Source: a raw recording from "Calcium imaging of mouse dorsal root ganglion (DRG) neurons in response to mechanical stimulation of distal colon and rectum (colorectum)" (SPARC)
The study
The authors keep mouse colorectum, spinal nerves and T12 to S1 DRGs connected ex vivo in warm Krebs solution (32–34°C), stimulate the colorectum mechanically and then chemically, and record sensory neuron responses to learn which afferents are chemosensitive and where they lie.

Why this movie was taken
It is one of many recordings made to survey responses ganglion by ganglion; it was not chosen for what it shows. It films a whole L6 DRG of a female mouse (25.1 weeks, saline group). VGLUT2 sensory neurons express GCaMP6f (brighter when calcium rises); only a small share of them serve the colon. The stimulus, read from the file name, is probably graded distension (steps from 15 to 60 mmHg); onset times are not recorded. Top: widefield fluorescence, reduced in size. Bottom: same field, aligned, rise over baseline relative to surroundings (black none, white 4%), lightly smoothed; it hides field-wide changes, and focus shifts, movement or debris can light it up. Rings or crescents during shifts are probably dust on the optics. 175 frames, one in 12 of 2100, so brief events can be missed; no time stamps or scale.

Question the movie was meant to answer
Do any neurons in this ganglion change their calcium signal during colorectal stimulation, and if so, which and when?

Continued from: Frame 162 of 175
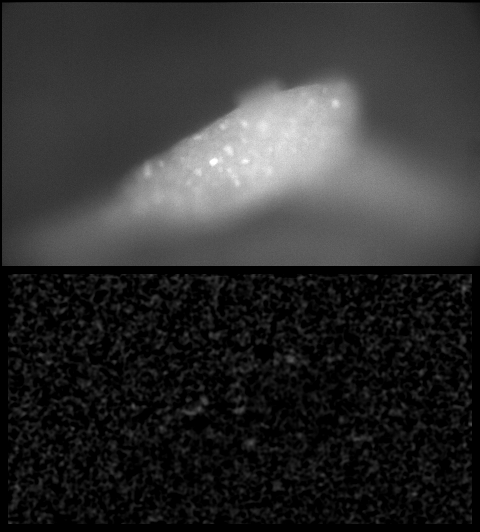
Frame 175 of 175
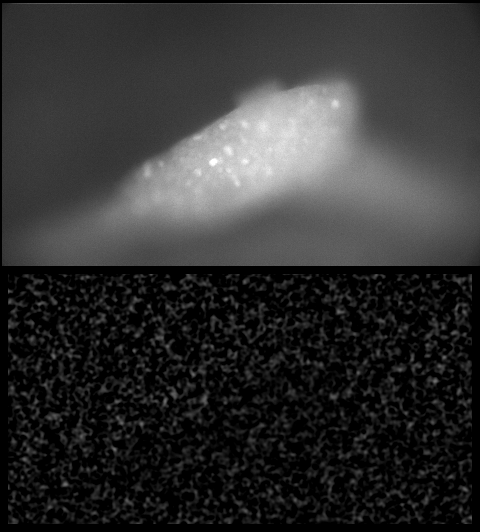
The ganglion's sensory neurons end the recording close to baseline, with one probably weakly active. At the earlier site just inside the long margin, between the bulge and the isolated bright neuron, a compact GCaMP6f rise begins at 162 to 163, is strongest at 169 to 170, about 3% in the raw fluorescence, and weakens from 172. A few spikes could admit that much calcium, so the neuron there has probably fired again. A faint streak along the margin accompanies it and the tissue shifts slightly at 164, but neither explains a filled peak several frames later. This firing comes after the last large displacement of the ganglion, so held distension did not drive it; delayed or spontaneous activity could. The spot toward the tapered end flickers again at 166, which leaves it doubtful.

By 175 the crescents and dark patches vanish together while the map's grain rises, so that last step is not calcium clearance and faint activity could be hidden.

The strong blunt-end neuron stays quiet. It was silent before the first displacement, fired repeatedly across the four, and has been almost silent since the last one ended. That pattern fits a colonic stretch afferent, but without a pressure record or tracing neither distension nor colonic identity is proven.

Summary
DRG sensory neurons carry signals from peripheral tissues, including the colorectum, to the spinal cord. Stretch can open mechanically gated channels in gut afferent endings. Resulting spikes may invade the soma, where calcium enters and GCaMP6f brightens until pumps and exchangers clear it.

The ganglion lay still until frame 23, then was displaced four times, at 24–48, 57–81, 89–113 and 122–146. Each pull lasted about 25 sampled frames, close to 5 s if the whole recording lasts about 35 s. Recordings of this ganglion at three other focal planes repeat this pattern almost frame for frame. It matches the four 5 s pressure steps used in similar work (PMC6513768), so the pulls are probably distension steps tugging the nerve.

Most resolvable VGLUT2 somata showed no convincing change. One dim neuron on the interior side of the isolated bright soma, toward the blunt end, was silent before the first pull. It rose weakly at 26–32 and 37–39, more clearly at 71–77 and 83–89, then strongly near 101, at 111–121 and near 140. After 147 it stayed near baseline apart from a small transient at 155. A cell just inside the long margin (50–84, again 163–173), a blurred cell at the marginal bulge and another beside the isolated bright soma also probably fired.

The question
Yes, with limits. One neuron toward the blunt end very likely changed its calcium, from two frames after the first displacement until the last ended. Frames 114–121 show it best, as a compact, filled rise in one fixed place; its raw fluorescence rose about 9% at the peak. The cell inside the long margin is a probable responder. The bulge cell is too: it rose within about four frames of each pull, though movement remains a rival. Sharp, active somata at the matching places in recordings at other planes support both, and the blurred cell beside the isolated bright soma. Stimulus timing is inferred from displacement, not recorded, so neither distension as the cause nor colonic identity is proven. Sparse sampling and focus limits mean that other responders could be missed.

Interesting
1. The blunt-end neuron started with the first pull, yet its firing did not simply follow the steps. It grew across the series, burst between the second and third pulls, and stayed high after the third was released. After-discharge, incomplete emptying of the gut, or sensitisation could explain this. I am confident of the timing, not the cause. Synchronised pressure and spike recording at full frame rate would separate these.

2. The clear responder was barely visible at rest, as were the other likely ones, while the brightest somata stayed quiet. Low resting calcium or low indicator level could make responders dim, and bright cells may be saturated with indicator or serve other targets. I am confident of the contrast, though few cells are involved. Retrograde tracing from the colorectum, plus a calcium ionophore to test each soma's indicator range, would help.

3. The ganglion itself may report the stimulus. The first pull would be the mildest step if pressure rose in order, so a response to it would suggest a low-threshold afferent. My confidence is moderate, because displacement may not scale with pressure, and the cell's early signals were small. Repeated steps in random order, with unstimulated and nerve-cut controls, would test it.

